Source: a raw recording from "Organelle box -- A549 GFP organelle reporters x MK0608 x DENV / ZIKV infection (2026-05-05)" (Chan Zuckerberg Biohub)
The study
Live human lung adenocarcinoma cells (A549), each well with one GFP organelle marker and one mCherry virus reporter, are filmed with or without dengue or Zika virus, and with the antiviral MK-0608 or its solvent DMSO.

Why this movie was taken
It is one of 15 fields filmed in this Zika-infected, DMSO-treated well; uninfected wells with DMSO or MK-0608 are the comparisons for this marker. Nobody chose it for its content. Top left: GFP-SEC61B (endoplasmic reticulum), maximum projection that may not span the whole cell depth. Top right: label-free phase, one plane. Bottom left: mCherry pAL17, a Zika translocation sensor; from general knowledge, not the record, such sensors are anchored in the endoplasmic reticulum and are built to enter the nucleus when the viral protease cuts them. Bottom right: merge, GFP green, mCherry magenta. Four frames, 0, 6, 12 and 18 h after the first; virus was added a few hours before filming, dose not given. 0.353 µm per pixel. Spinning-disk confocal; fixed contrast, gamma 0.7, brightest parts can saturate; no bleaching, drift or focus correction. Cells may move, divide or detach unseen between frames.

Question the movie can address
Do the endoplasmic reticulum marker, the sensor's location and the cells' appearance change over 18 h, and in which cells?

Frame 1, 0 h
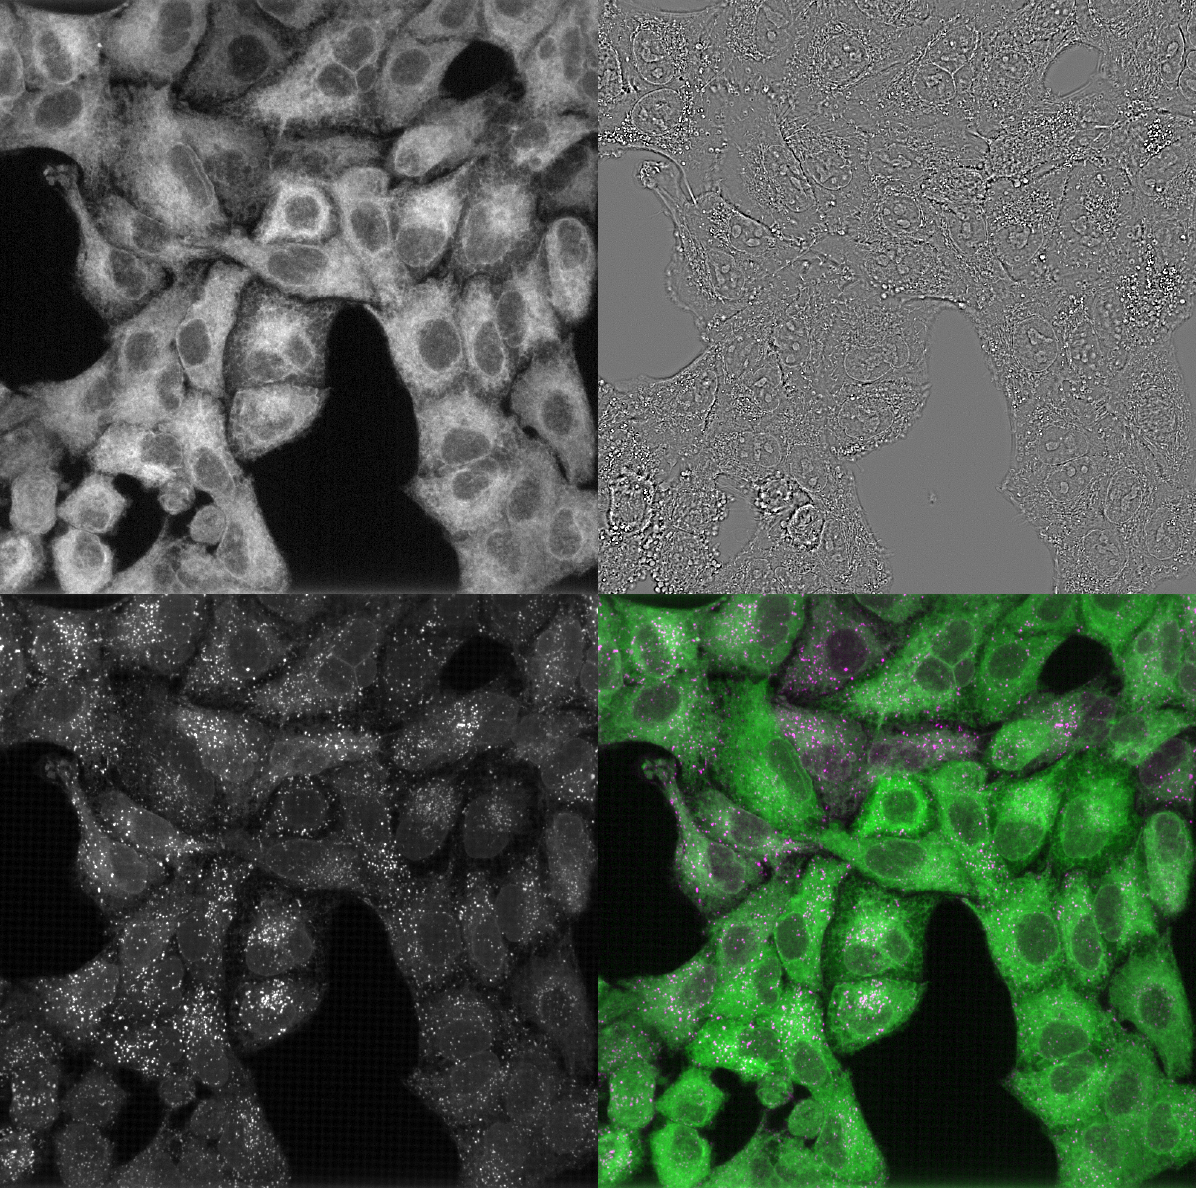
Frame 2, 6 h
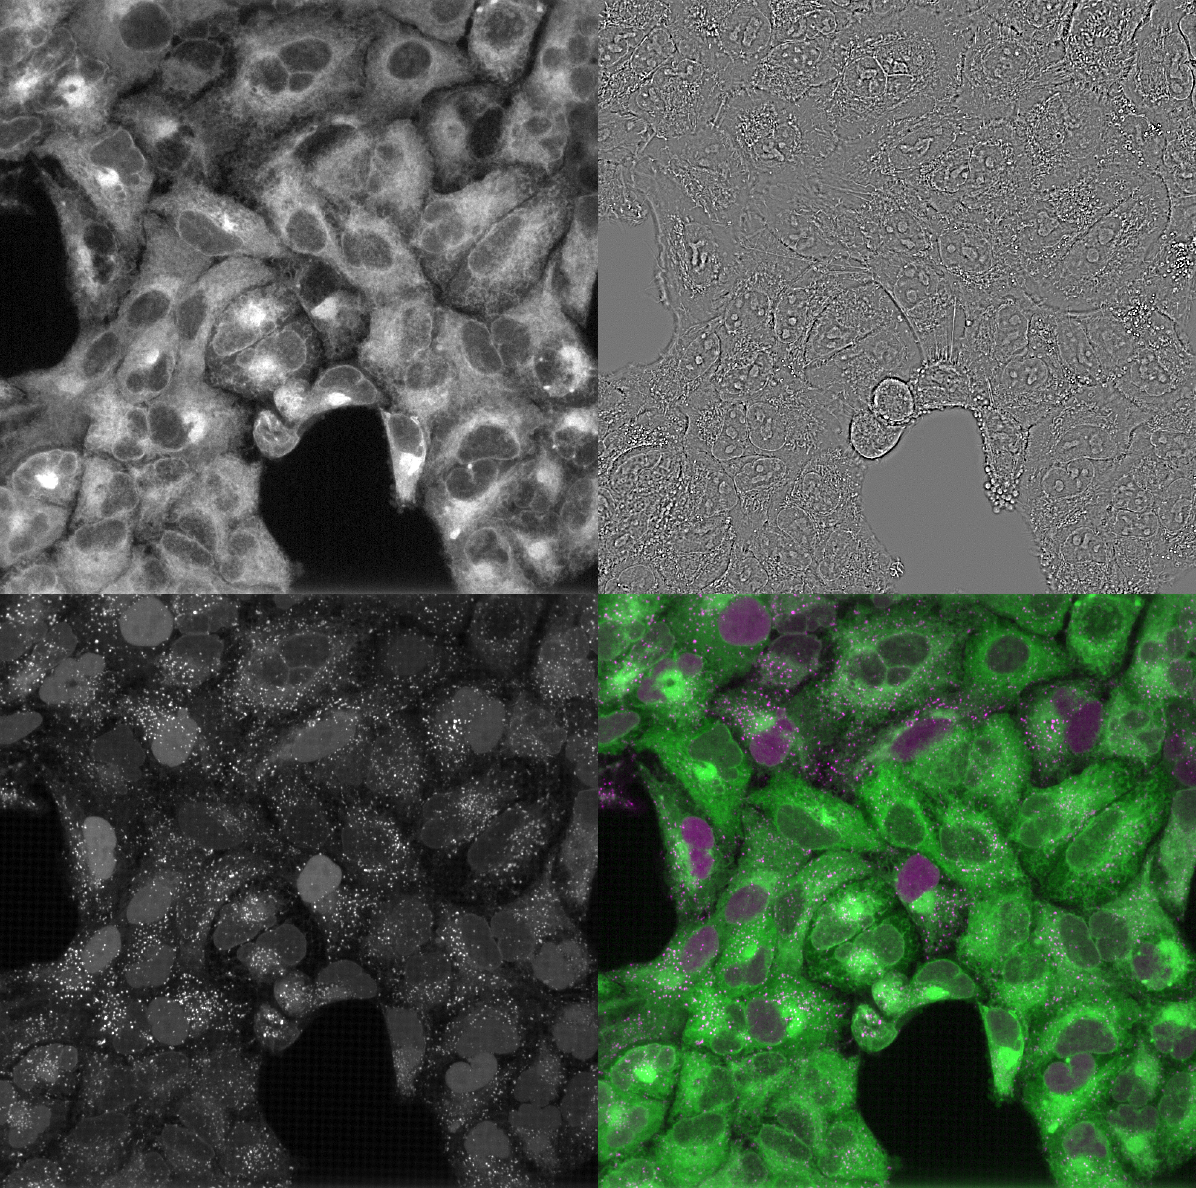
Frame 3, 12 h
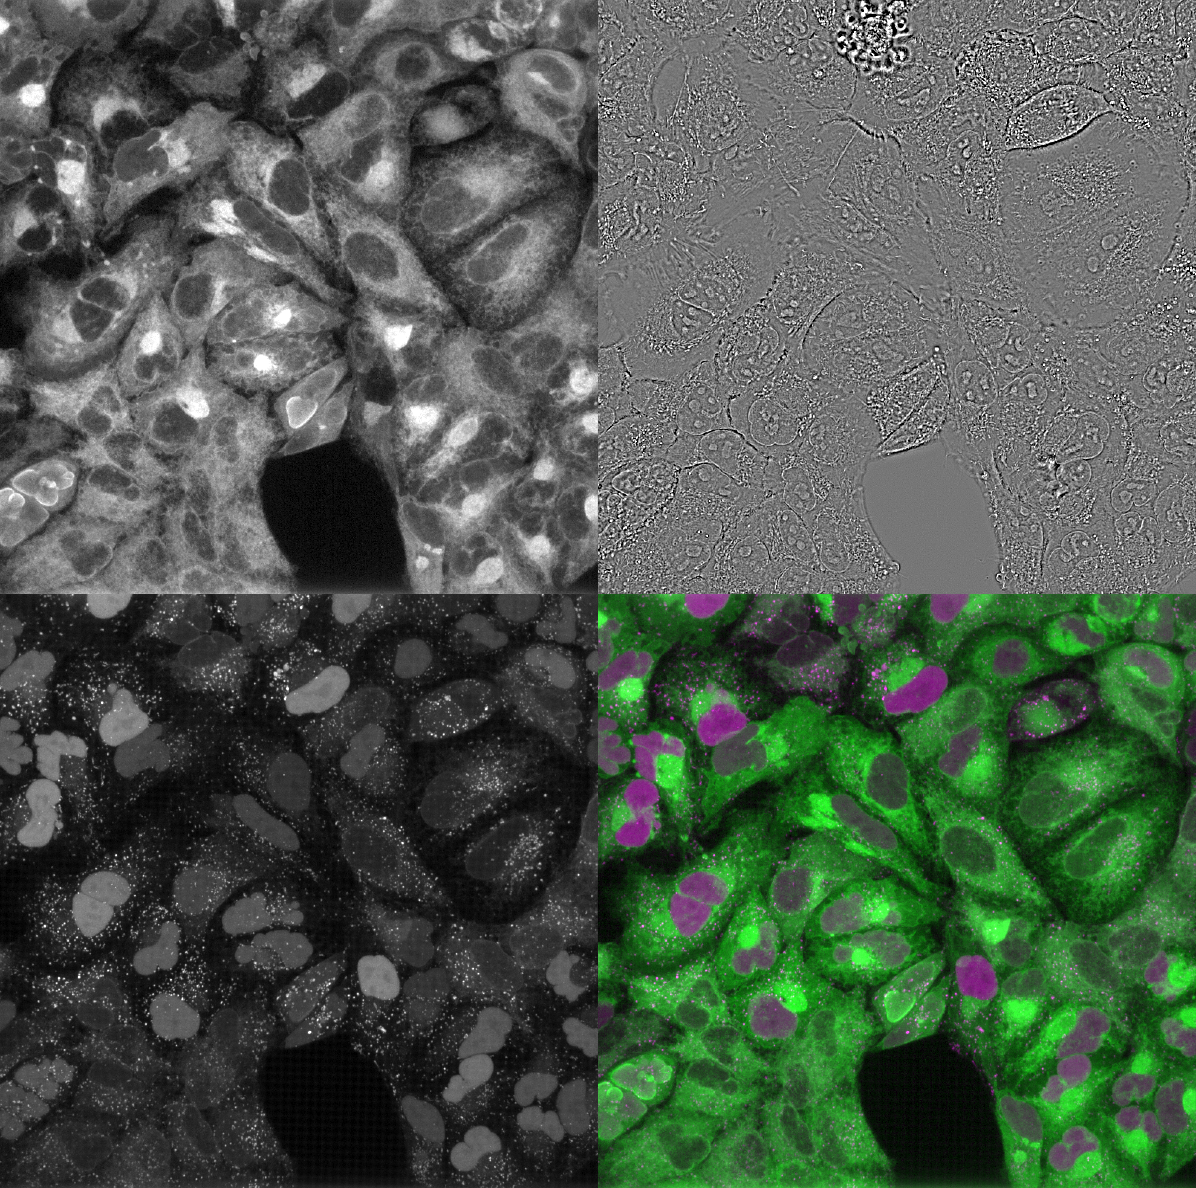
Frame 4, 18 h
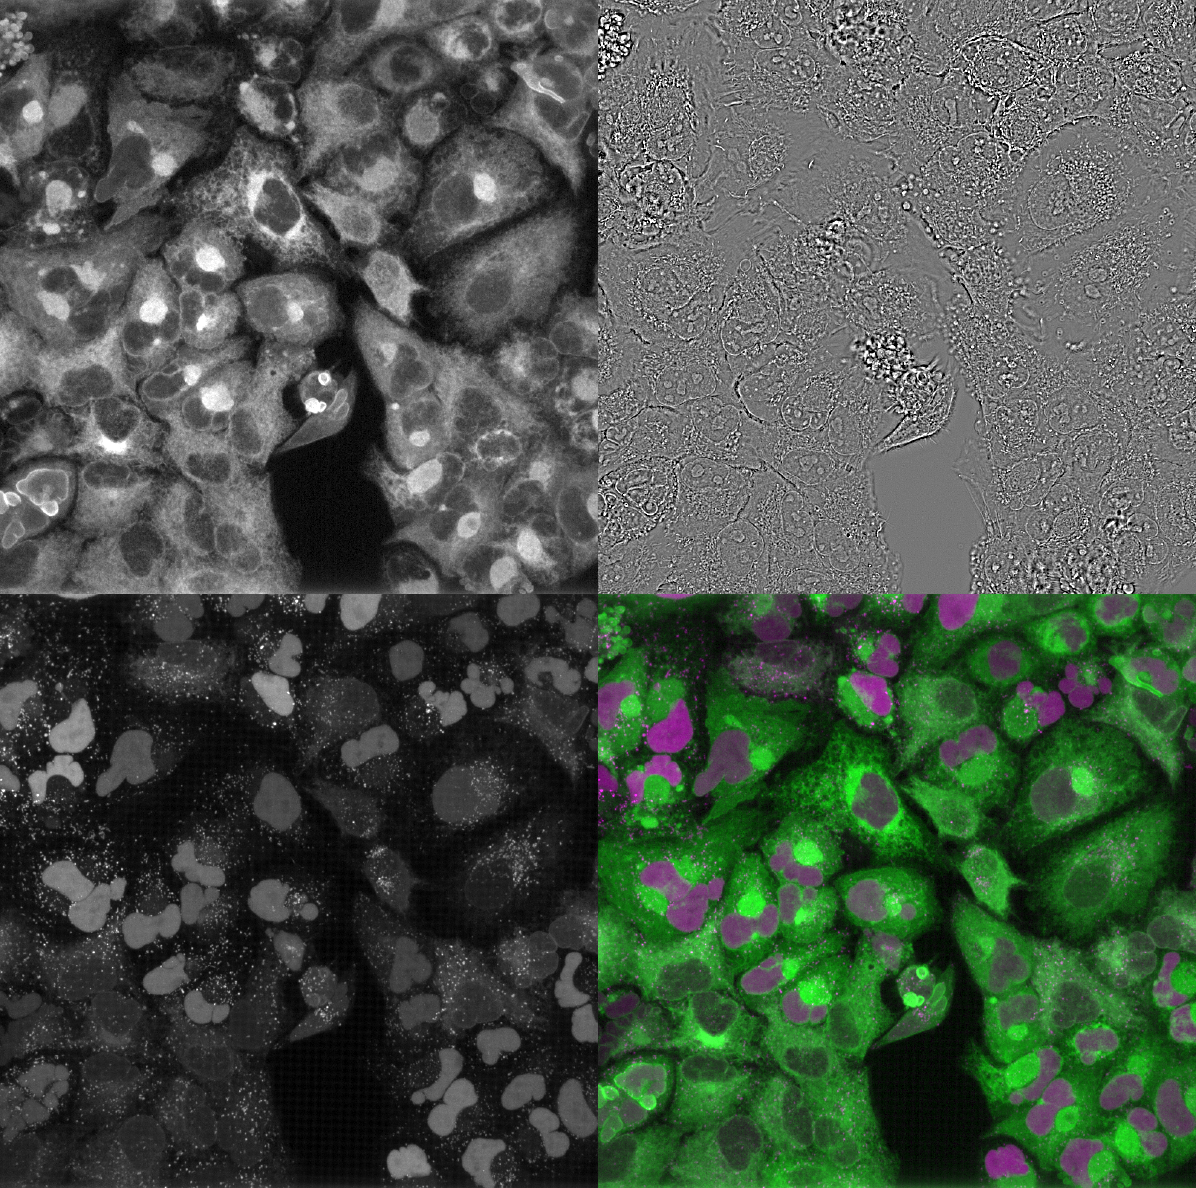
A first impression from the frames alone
The condensed ER body does not visibly concentrate the ER-anchored sensor. Seen: SEC61B becomes very bright in the juxtanuclear bodies, but the sensor panel shows no matching bright bodies; mCherry sits in nuclei and scattered puncta. Known: sensors of this type are ER-anchored, so simple crowding of ER membrane should raise uncleaved sensor along with SEC61B. Inference: the sensor may be cleaved almost completely in the body, excluded from it, turned over, or poorly ER-localised from the start, since it is already punctate at 0 h. The body could therefore be a selective SEC61B domain and not bulk ER. Saturated GFP could hide weak mCherry in the merge.

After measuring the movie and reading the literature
Virus sensor does gather in condensed ER
In Zika-infected cells the compact body of packed endoplasmic reticulum looks free of the membrane-anchored virus sensor, but measured faint sensor light is about twice as strong inside most bodies as around them (47 of 54 at 18 h), so its apparent absence is mainly a display effect.

The tests that would settle this (raw z-stacks, a second ER marker, a protease-resistant sensor) cannot be run here, and enrichment of the sensor is clearly less than that of SEC61B. What the pixels do show is that the sensor is not generally missing from the body.

Zika-infected A549 cells in this well pack SEC61B-labelled ER into a compact body beside an often lobed nucleus. The first reader saw no matching bright mCherry and suggested a selective SEC61B domain or near-complete cleavage. At the supplied contrast that impression is fair: nuclei and puncta dominate. With the dim range expanded, many bodies appear as smooth mCherry patches with the GFP outline.

With gamma undone and puncta and sensor-filled nuclei masked, diffuse mCherry is 2.2-2.4 times the surround against 2.9-3.3 for GFP, and exceeds 1.2 times in 64/67, 76/83 and 76/87 bodies at 6, 12 and 18 h. In a stricter bright set the counts are 34/35, 51/55 and 47/54, and 12/12, 15/15 and 15/16 in the main movie. Controls equally near nuclei but without a body give 0.92-0.98, and the result holds more than 12 px from masked nuclei. All fields come from one well and may overlap.

GFP bleed-through is limited by GFP-dense bodies in sensor-poor surroundings, which carry almost no mCherry; they also show that the method reports absence. Saturation cannot raise mCherry. Maximum projection, cell thickness and unresolved puncta may add to the ratio and cannot be excluded as partial causes. Display gamma and fixed contrast, by contrast, explain why the patches are overlooked.

Against this reading: the mCherry/GFP ratio of bodies relative to surround falls from 0.89 at 0 h to 0.57 at 18 h, though only to 0.88 in the main movie; 7 of 54 strict bodies are unenriched at 18 h; and mCherry excess correlates with nuclear signal at 6 and 12 h. Some extra loss or partial exclusion in the body therefore remains open. The relative ratio does not fall with local nuclear sensor.

The plain inference is that ER crowding raises SEC61B and leftover anchored sensor together, while the pool shrinks inside (15.2 to 6.8) and outside (6.7 to 3.2) from 6 to 18 h, presumably by cleavage. In uninfected wells the diffuse sensor already follows SEC61B.

The body is known: Zika concentrates ER into perinuclear replication compartments (PMC10754076), where membrane and lumenal ER markers are dense together in another cell line (PMC7708840). Similar reporters exist (PMC9640912). The record has no paper, and no stain identifies the body here.

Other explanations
1. Near-complete cleavage in the body as the rule: about 4%. Against: mCherry exceeds surround in 47/54 strict bodies at 18 h, and the relative ratio does not fall with local nuclear mCherry (rho 0.10, P 0.18). For: relative ratio falls 0.89 to 0.57. A moderate extra local loss is not excluded.
2. General physical exclusion or a selective SEC61B domain: about 4%. Against: same counts. For: single bodies, e.g. other3 18 h at 282,552 (2.9 vs 4.1), and sub-proportional enrichment; partial selectivity remains open.
3. Bleed-through as main cause: about 2%. Sensor-poor bodies give <=0.017 per GFP unit vs median slopes 0.09-0.23.
4. Puncta, thickness in projection or nuclear haze as main cause: about 12%. For: puncta gather there (6.2 vs 4.4 per 1000 px at 18 h); mCherry excess correlates with nuclear signal at 6 and 12 h (rho 0.46, 0.29; 0.07 at 18 h). Against: masks, outline match, near-nucleus controls 0.92-0.98, and persistence >12 px from masked nuclei. Thickness within the body itself cannot be tested without z-stacks.
5. Sensor poorly ER-localised from the start: partly true. Puncta are abundant in uninfected cells, but a diffuse pool tracks SEC61B.

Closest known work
Nearest: PMC10754076 (opened, passages read). ZIKV concentrates host ER (RR-mNeonGreen) into large perinuclear compartments rich in dsRNA and NS proteins. Same kind of body; differs in ER marker, and no cleavable sensor in the passages read.

PMC7708840 (opened, passages read): Sec61beta-GFP and a lumenal ER marker are both dense in the dsRNA-positive central ER after ZIKV, attributed to closer tubule spacing. Same idea of crowding; differs: U87, fixed, 48 h, no sensor.

PMC9640912 (opened, passages read): FlavER, an ER-anchored NS2B3-cleaved reporter, enters nuclei while perinuclear ER intensity rises in DENV. Same sensor logic; differs: DENV in U2OS live imaging, no body/surround ratio of uncleaved reporter in the passages read.

PMC13517270 (opened, searched words not matched; abstract opening): ZIKV NS3 drives replication-compartment-like structures.

What is left: only a body/surround ratio for the sensor in this well, which is expected from crowding.

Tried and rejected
- First ring measurement excluded nuclei by the mCherry/GFP quotient, which biases the ring low; replaced by masks, profiles and placement controls.
- A loose detector also picks up ordinary dense ER, including in uninfected and 0 h fields, so its counts are not body counts; a strict set was added, which still includes 18 dense regions at 0 h in infected fields.
- Pixelwise mCherry-GFP correlation falls with infection (main 0.48 to 0.16; local 0.77 to 0.21). This looks like loss of co-localisation, but sensor-filled, GFP-dark nuclei lower it, so it is not evidence of exclusion.
- Relative body sensor vs nuclear translocation: no decline (rho 0.10).

